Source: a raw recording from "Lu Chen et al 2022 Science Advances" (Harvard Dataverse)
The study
The authors recorded barrel cortex calcium and filmed behaviour in awake head-fixed mice given air, heat or von Frey stimuli to the face, with full or no whiskers. Their code scores stimuli, whisking and wiping. Six mice had miniscope imaging in six sessions each; 18 other sessions used fibre photometry.

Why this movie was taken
It is one session of that collection: C57 mouse c2h5 on a wheel, whiskers trimmed off, with noxious hand-held 0.4 g von Frey pokes (under 1 s) to the whisker pad every 20-30 s. Stimulus times were not deposited. Large left panel: local dF/F of synapsin-GCaMP6f in layer 2/3 around the C2 barrel (brighter = more calcium; white = +7.0%), smoothed, broad background changes subtracted; vessel outlines can come from motion or blood volume. Top right: raw fluorescence, half size. Bottom right: behaviour camera; tool or fingertip may enter. One-photon, motion-corrected. 160 frames, 0.2 s each (mean of 4 at 20 Hz), 117.0-149.0 s of a 19-min recording. Camera sync is approximate; sub-second lags are unreliable and whisk cycles unresolved. Pixel size unknown. The excerpt was not chosen for content.

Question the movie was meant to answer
Does calcium activity in this field change with facial pokes or the mouse's movements, and if so where and when?

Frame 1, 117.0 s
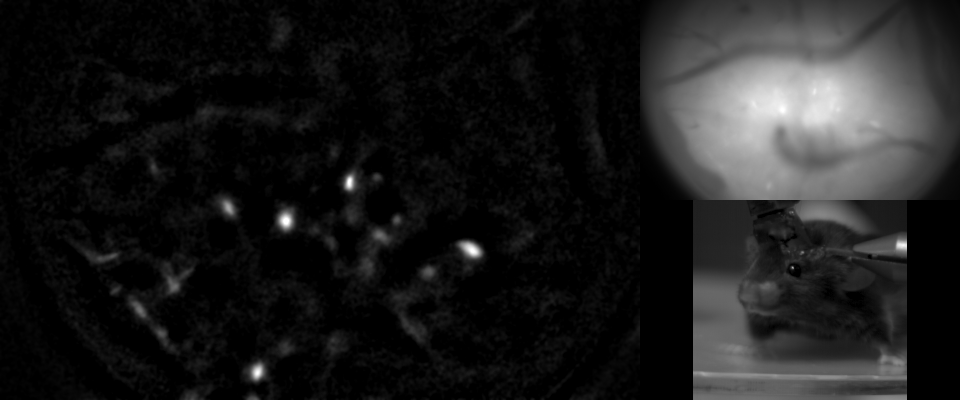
This is the layer 2/3 network around the C2 barrel of an awake mouse, where touch and possibly pain from the face meet signals about the animal's own movement. Normally, trigeminal afferents from the whisker pad relay through brainstem and thalamus to cortex, where layer 4 and other inputs drive layer 2/3 neurons that, in other work, fire sparsely. Spikes open voltage-gated calcium channels, and GCaMP6f reports the calcium rise within tens to hundreds of milliseconds, fading more slowly. Synapsin drives it in neurons generally, so excitatory cells and interneurons are not distinguished. Trimming removes the whisker shafts but leaves follicles and skin innervated, so a 0.4 g poke can still recruit touch receptors and nociceptors. The experiment asks whether pokes, or movements such as whisking and wiping, change this activity.

Now the network is sparsely active: about five compact, probably somatic sources have high calcium, scattered among mostly quiet tissue, with a few weaker neighbours. These cells have probably fired within the last second or so. The linear signals near the field edge more likely reflect vessels or motion. No poking tool is visible at the whisker pad and the mouse is not wiping, so this activity could be spontaneous or movement-related; one frame cannot say which.

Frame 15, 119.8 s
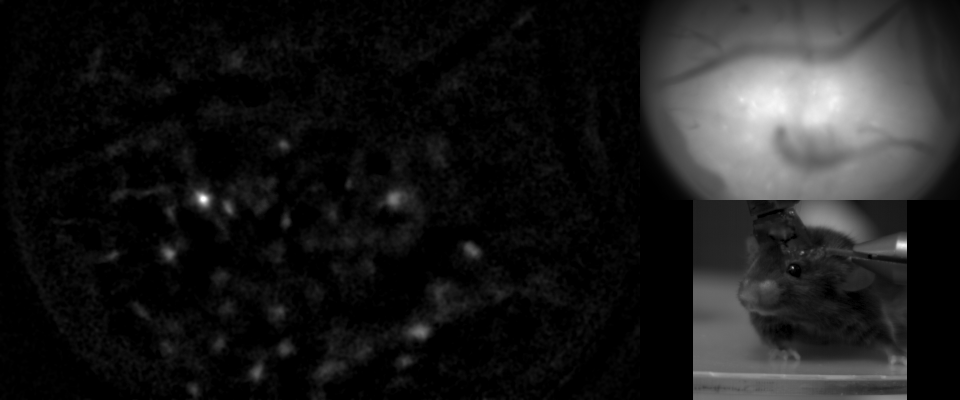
Activity is passing from one small set of neurons to another rather than rising in all of them at once. The cells that were active first lose calcium over about two to three seconds, while a neighbour of one of them climbs from faint at 118.0 s to the strongest signal by 118.8 s and is still high now. That climb takes several tenths of a second, longer than GCaMP6f needs for a single spike, so the cell probably fired a burst or train. Dimmer sources, perhaps deeper or less active cells, also come on at different times.

Raw fluorescence also looks higher across the central tissue, which could reflect shared neuropil activity that the local dF/F removes, though blood volume or focus could contribute.

The mouse shifts its forepaws on the wheel, but no tool touches its face and it does not wipe. This turnover is therefore more likely ongoing or movement-related than poke-evoked.

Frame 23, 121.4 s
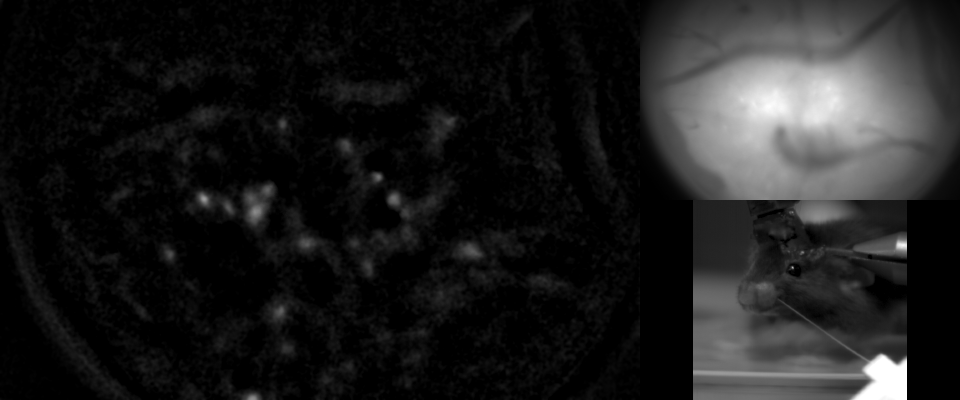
The cortex changes which neurons are active as the mouse starts to move, and most of this happens before the filament visibly reaches the face. From 120.0 s the forepaws blur and the body stretches low, probably running, while the filament comes in from behind. Its tip reaches the rear of the whisker pad only at about 121.2-121.4 s, still straight, so its full bending force is not evident.

A tight group of neurons beside the previously strongest cell brightens from 120.6 s and is clear by 120.8 s. A small cell farther across the field peaks around then and fades, while the earlier strongest cell and several lower sources lose calcium. In other work, running and whisking alter layer 2/3 firing through motor and neuromodulatory inputs, a plausible cause here; filament contact with cheek fur could also contribute.

Two more sources, visible at 121.4 s, coincide with contact, but uncertain sync prevents calling them poke-evoked. Stronger vessel and rim outlines suggest brain motion or blood-volume change.

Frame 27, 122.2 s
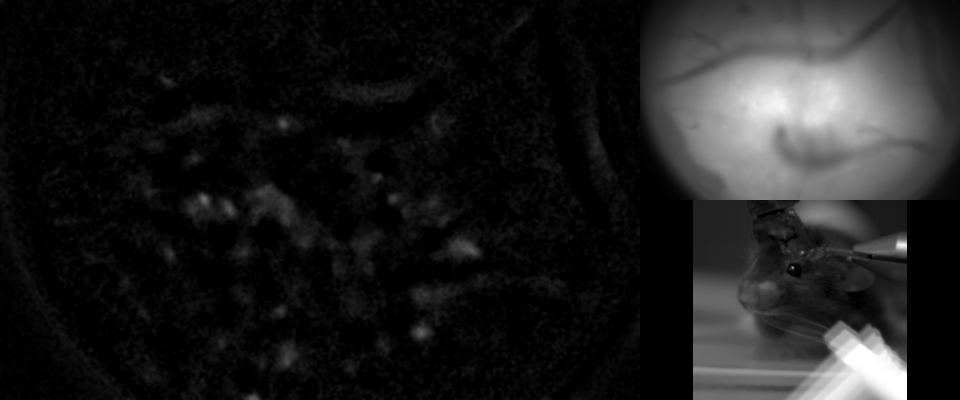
The filament now appears to load the face, but the layer 2/3 network has not answered with a broad rise in calcium. The filament stays straight at the rear of the whisker pad until about 121.8 s, then moves at 122.0 s and bows as the hand pushes forward at 122.2 s. Its tip now lies lower, near the mouth, so it may have slid along the skin, exciting touch receptors and perhaps nociceptors. The forepaws keep moving until about 122.0 s, and the mouse then looks more hunched.

Activity keeps changing hands. A small cell peaks at 121.6-121.8 s and fades, and the tight group dims into a diffuse patch, while its two neighbours stay active. One lower cell, faint at 121.8 s, is clear at 122.0 s; it starts before the visible bend, so ongoing movement or light contact could explain it. Fading rim outlines suggest less brain motion. A poke response may still be developing.

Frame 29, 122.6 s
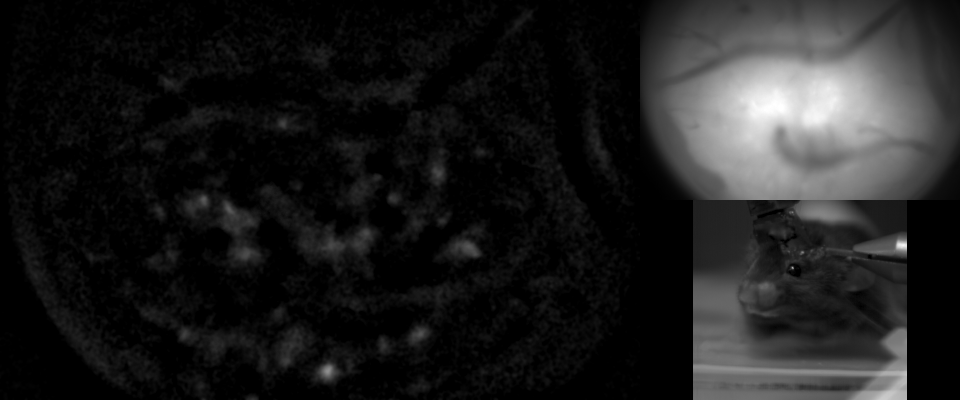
The layer 2/3 tissue brightens as a whole just as the poke ends, and a few cells join in. The filament is still at the whisker pad at 122.4 s, straighter than before, which suggests its load is easing. By 122.6 s it has left the face and the hand is withdrawing.

Calcium changes little at 122.4 s. At 122.6 s raw fluorescence steps up across the entire field, by about 5% of its displayed brightness and most in one lower patch. The local dF/F removes most of such a shared signal, yet a lower cell that had been dark becomes the strongest source, and diffuse patches beside the active pair and across the centre brighten. Dendrites, axons and out-of-focus cells active together would do this; large background fluctuations are typical of one-photon imaging (PMC5871355).

This is the first strong candidate for a poke response, about 0.4 s after the visible bend, through touch or release of the skin. The mouse has been running since 120.0 s without such a rise at running onset, but a flinch or added arousal could contribute. The field does not shift sideways, and stronger vessel and rim outlines are expected when tissue around the vessels brightens; axial motion or blood volume remains possible. No wiping is visible.

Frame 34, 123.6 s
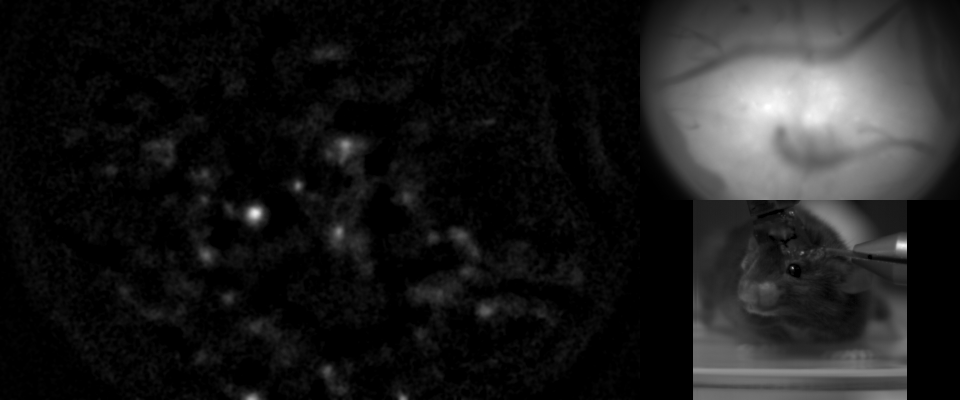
The layer 2/3 tissue peaks in its shared rise just after the poke, then within about half a second returns to handing activity between small groups of cells while the mouse runs. Raw fluorescence is highest at 122.8 s, nearly 10% above its level before the rise and the largest excursion so far, and loses more than half of that by 123.2 s. GCaMP6f can follow such a decay, whereas blood flow usually changes more slowly. A lower patch brightens most, then a central one. The large vessels turn dark against them, so the light probably comes from tissue around the vessels, much of it neuropil.

The lower cell peaks at 122.8 s, then fades. A small central cell peaks at 122.8-123.0 s and declines. Its neighbour emerges at 123.2 s and becomes the strongest source by 123.6 s, a climb that suggests repeated spiking. It starts over half a second after the filament left, so movement, arousal or slower recurrent activity fits it better than direct touch drive.

The paws stride with the body stretched until about 123.2 s, then the mouse gathers itself and its trunk swings round behind the fixed head by 123.6 s. This could be escape, but it was moving before contact, so the poke and a poke-boosted movement cannot be separated as drivers of the shared rise. No forepaw reaches the face.

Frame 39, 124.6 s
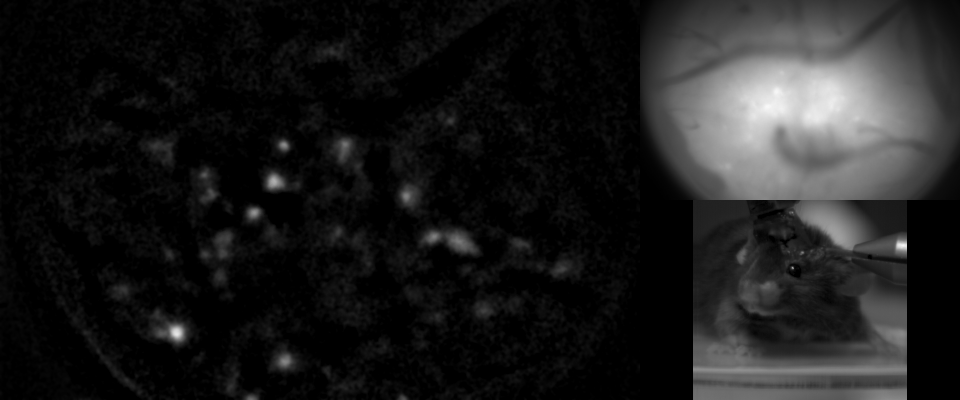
The layer 2/3 network keeps recruiting new cells one after another, about one to two seconds after the filament left, while the mouse changes posture. The central cell that was strongest at 123.6 s loses calcium steadily. Its close neighbour appears at 123.8 s, climbs within about 0.4 s, then begins to decline by 124.4-124.6 s. A third cell nearby joins from 124.2 s. Far from this trio, a cell near the field edge rises from 124.0 s to become one of the strongest by 124.6 s, probably through repeated spiking. Another low in the field peaks at 124.4 s, and a pair across the field brightens last.

These staggered, scattered onsets argue against one poke-locked volley. Posture or arousal signals, or ongoing local activity, are likelier, although delayed after-effects remain possible. The trunk repositions and settles lower, with no tool contact or wiping.

From 124.0 s a vessel darkens and an edge outline persists, suggesting a sustained brain shift or blood-volume change; this hardly explains the compact cells' separate timings.

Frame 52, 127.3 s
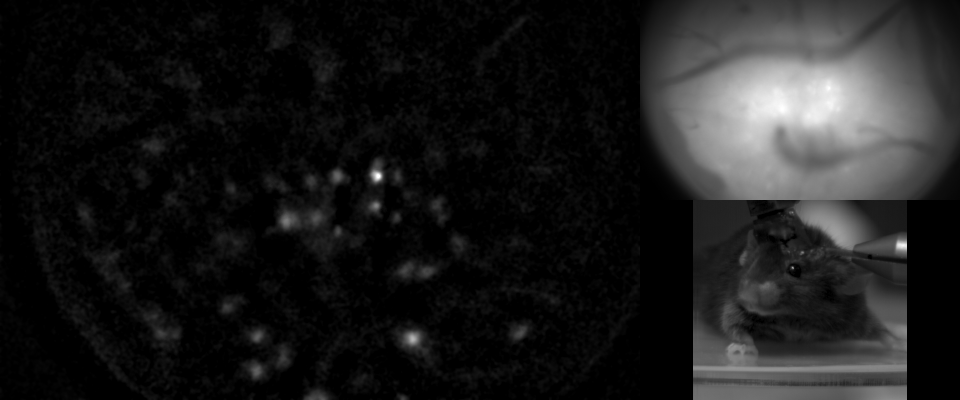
The layer 2/3 network first shifts its activity into the centre of the field, then quiets, and then recruits a new set of cells with no poke. By 125.1-125.5 s, several central neurons join the still-active pair across the field, while the cell near the edge stays high. From about 125.9 s most of these sources dim together over roughly a second, as expected if their firing falls and GCaMP6f signal decays. The mouse is still on a planted forepaw from 125.3 s, so reduced movement or arousal drive may contribute. It then makes one brief step at 126.3-126.7 s that jolts the wheel, and stands again.

Between 126.9 and 127.3 s, separate cells brighten in the centre and lower field. The strongest lies beside a fading cell rather than being that cell brightening again, and its neighbours hold their positions, which argues against a brain shift. Raw fluorescence also rises about 3% across the field, much less than after the poke.

No tool touches the face, and no wiping or sustained running accompanies this rise. Compact cells can therefore be recruited together without a poke. The step ended only a few tenths of a second earlier, so movement or arousal may have driven them; unresolved whisker-pad movement or spontaneous recurrent activity could too.

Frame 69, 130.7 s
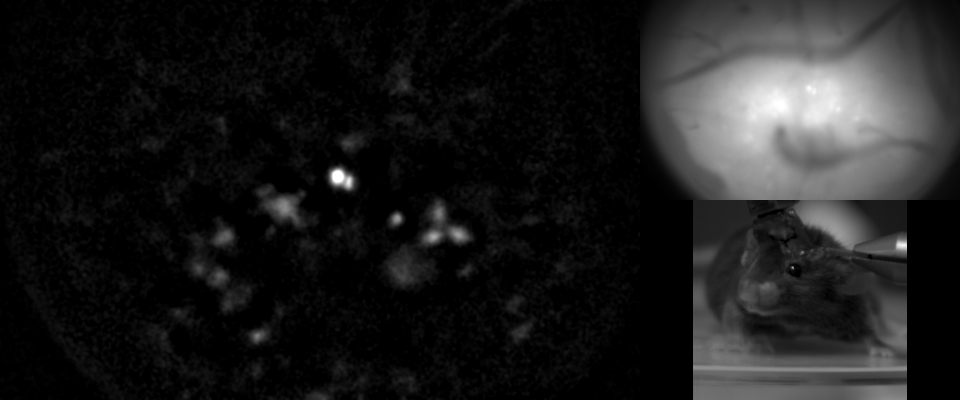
The layer 2/3 network recruits another joint group of cells without a poke, this time after the mouse starts to move. While the mouse is still propped on its forepaw, a central cell becomes the strongest source by 127.9 s, and two lower cells and one farther across the field stay high through 128.5 s, outlasting a single GCaMP6f transient and suggesting repeated firing.

A bright blurred object, probably the experimenter's hand, passes below the wheel at 128.3-128.5 s without reaching the face. The forepaws and wheel move from about 128.7 s and the body stretches, so the mouse may be reacting to what it saw or heard. Activity does not jump at once: the central cell dims until about 129.7 s while its touching partner brightens, then both are strong by 130.1 s. By 130.7 s a cluster across the field and two diffuse patches have joined, as the trunk swings round and the lower cells fade.

Vessel outlines strengthen with running but fade by 130.7 s, and the touching cells change separately, so brain motion is an unlikely cause. Motor, postural or arousal input probably contributes, but spontaneous turnover could also. No tool touches the face, and no wiping is visible.

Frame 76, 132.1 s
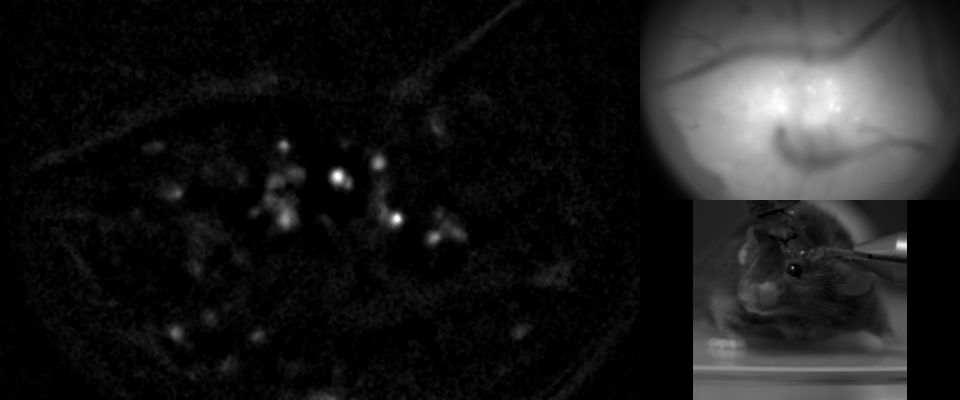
The layer 2/3 network holds its joint activity for about half a second as the mouse plants a forepaw, then lets it decay unevenly while other cells join. The brighter cell of the touching pair stays high until about 132.1 s, two seconds in all, which suggests continued firing. A cell between this pair and the cluster across the field climbs from 130.7 to 131.1 s and stays strong, while the cluster peaks near 131.1 s and fades. One diffuse patch disappears by about 131.5 s; the other gives way to smaller sources, with a compact cell appearing above it.

The forepaw is planted but the mouse is not at rest: its trunk swings round behind the fixed head at 131.3-131.7 s, while the joint activity is already fading. At 132.1 s, another central cell and a lower one brighten as the mouse shifts its trunk and forepaw again. Movement may recruit them, but no tool touches the face and no wiping is visible.

Vessel outlines stay visible through this turn. Delayed blood-volume change after running, or a posture-related brain shift, could explain them, but not the cells' separate time courses.

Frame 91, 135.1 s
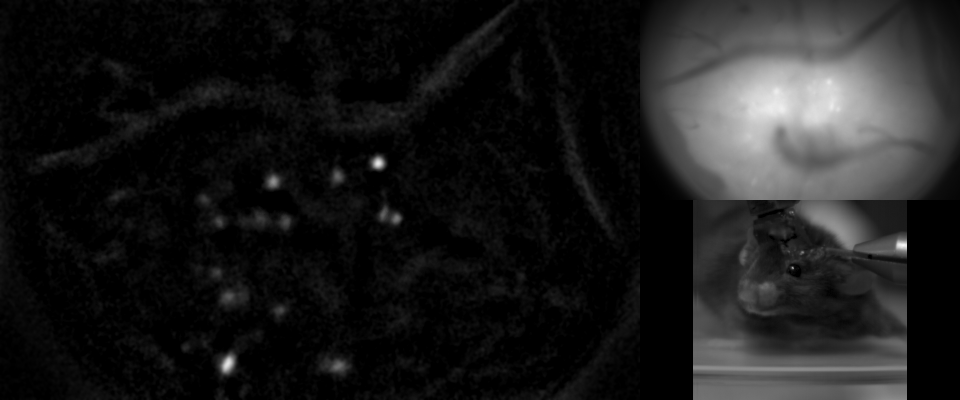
The layer 2/3 network keeps producing strong activity while the mouse stands still, so neither running nor a poke is needed to sustain it. From 132.7 to 134.7 s the animal holds one posture on a planted forepaw, with no tool at the face and no wiping. A central cell starts to rise at about 131.9-132.1 s, during the last small forepaw shift, and saturates the display by 132.5 s. It stays there until about 134.3 s, through nearly two seconds of stillness, and is still bright at 135.1 s, which suggests sustained firing. An elongated source just below it peaks around 132.7-133.1 s and fades; it could be a soma with a process, or overlapping cells.

Meanwhile the touching pair and the cluster across the field dim, a cell near the edge flares briefly, and lower cells join from 133.5 s. The lowest is clear by 134.7 s, before the mouse moves off at 134.9 s, so visible movement did not start these. Unseen whisker-pad movement, arousal or local recurrent activity may.

Raw fluorescence falls by about 3% across the field over the same stillness while vessel outlines strengthen. A fall in shared neuropil activity or a delayed rise in blood volume fits this better than a sideways brain shift, since the field keeps its position.

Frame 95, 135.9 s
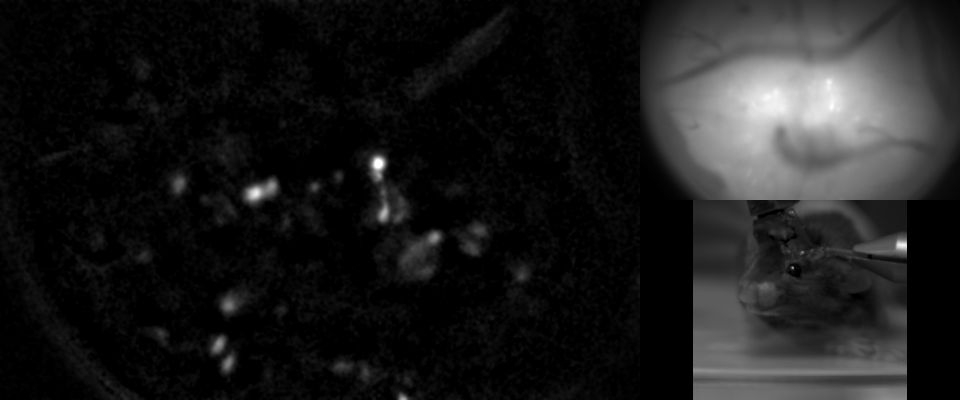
The layer 2/3 network recruits another joint group of cells while the mouse moves, again without a poke. The body is already blurred in probable running at 135.1-135.3 s, when the active set hardly changes. By 135.5 s a row of cells and a diffuse patch across the field have switched on. A partner beside one central cell also appears at 135.5 s and makes a bright touching pair by 135.7 s. By 135.9 s part of the row has dimmed, while the patch, an elongated source below the strongest central cell and a new cell beside the lowest one have brightened.

This resembles the rise at 130.7 s, as the trunk again swings round behind the head, so motor, postural or arousal input is a plausible shared drive. In other work, about a third of layer 2/3 barrel cortex neurons increased activity at running onset, and the increase lasted seconds (PMC6565743). The patch is probably neuropil or out-of-focus cells. Vessel outlines fade as the cells brighten, so brain motion or blood volume explains this rise poorly. No tool contact or wiping is visible. Raw fluorescence hardly rises here, unlike the field-wide step at 122.6-122.8 s, so running can recruit compact cells without reproducing that step.

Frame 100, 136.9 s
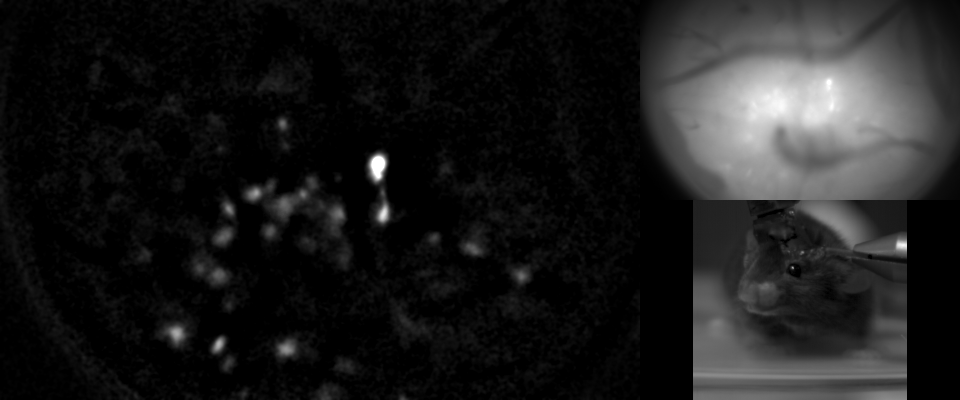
The layer 2/3 network moves its joint activity to the opposite side of the strongest central cell and recruits more neurons while the mouse keeps running. The diffuse patch that joined at 135.5 s fades by about 136.5 s. Meanwhile, cells around and below the touching pair switch on in steps: several by 136.3 s, more along the flank and in the lower field by 136.5 s, and a hazy cluster by 136.7-136.9 s. The pair itself dims. The staggered onsets suggest successive local recruitment rather than one shared volley. The haze is probably neuropil or overlapping out-of-focus cells.

The strongest cell saturates the display again from 136.1 s, suggesting renewed repeated firing. The spot also lengthens because a touching neighbour just below it fires too and saturates by 136.3 s. This neighbour is probably the cell that was strongest at 127.3 s. The separate source farther below stays bright.

Striding paws, then the trunk swinging round by 136.9 s, make locomotor or arousal drive plausible, though strong activity was also sustained at rest. Vessel outlines fade as the cells brighten, so motion explains little. No tool touches the face, and no wiping is visible.

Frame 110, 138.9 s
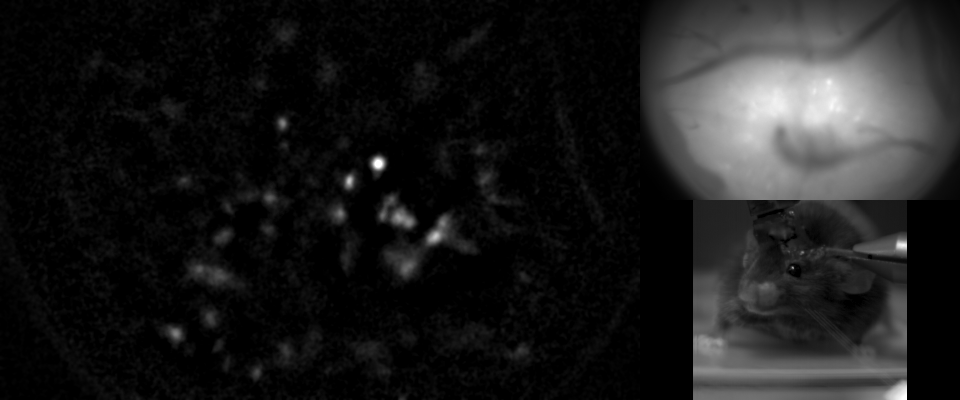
The layer 2/3 network quiets while the mouse stands, then recruits a new, tight group of cells as running resumes and the filament returns. From 137.3 to 137.9 s the forepaw is planted, and by 138.3 s the hazy cluster beside the strongest cell has mostly faded, consistent with fewer cells firing and GCaMP6f decaying. The strongest cell stays saturated, so it probably continues firing; its spot shrinks because the touching neighbour decays from 136.9 s.

The paws blur from 138.1 to 138.5 s with little new activity. By 138.9 s, cells around the fading source below the strongest cell, an elongated neighbour and a diffuse patch are all bright, and the filament lies against or very near the cheek behind the whisker pad. Its doubled outline suggests it is moving, and no clear bend shows its force.

Light touch of the cheek fur could contribute, but the trunk swings round here as it did in the unpoked rises at 130.7 and 135.9 s, so movement drive is at least equally plausible. Vessel outlines strengthen from 138.3 s, before the cells, so they may contribute to the haze but hardly to the compact sources. No wiping is visible.

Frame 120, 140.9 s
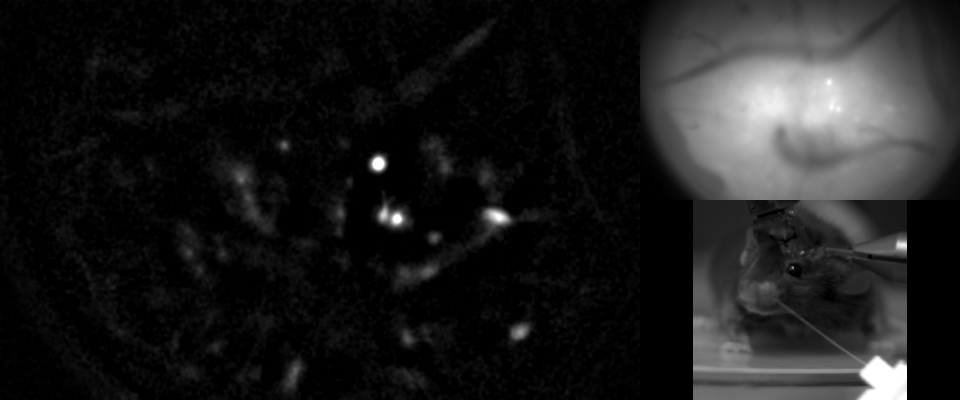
The layer 2/3 network completes its joint rise before the filament clearly reaches the whisker pad, then most of it decays. By 139.3 s the mouse again stands on a planted forepaw, while several lower-field cells and a cell below the strongest one brighten. That cell soon saturates the display and, like the strongest cell, remains bright through 140.9 s, which suggests sustained firing. Its hazy neighbours and most scattered sources fade by 140.3-140.5 s.

The filament advances gradually and its tip overlaps the whisker pad by about 140.3 s, still straight, so force is not evident. The 138.9 s rise is therefore a weak poke candidate; activity carried over from running fits better, although light fur contact remains possible.

A cell farther out starts to brighten at about 140.5 s, soon after the tip reaches the pad, and is nearly saturated by 140.9 s. It is the best-timed candidate for light touch here. However, the mouse takes a small step at 140.1 s and its paws move again from 140.5 s, so movement is as likely. The band reaching the cell strengthens with other vessel outlines, so brain shift or blood volume probably produces the band and may enhance the cell's signal. Raw fluorescence does not rise across the field. No wiping is visible.

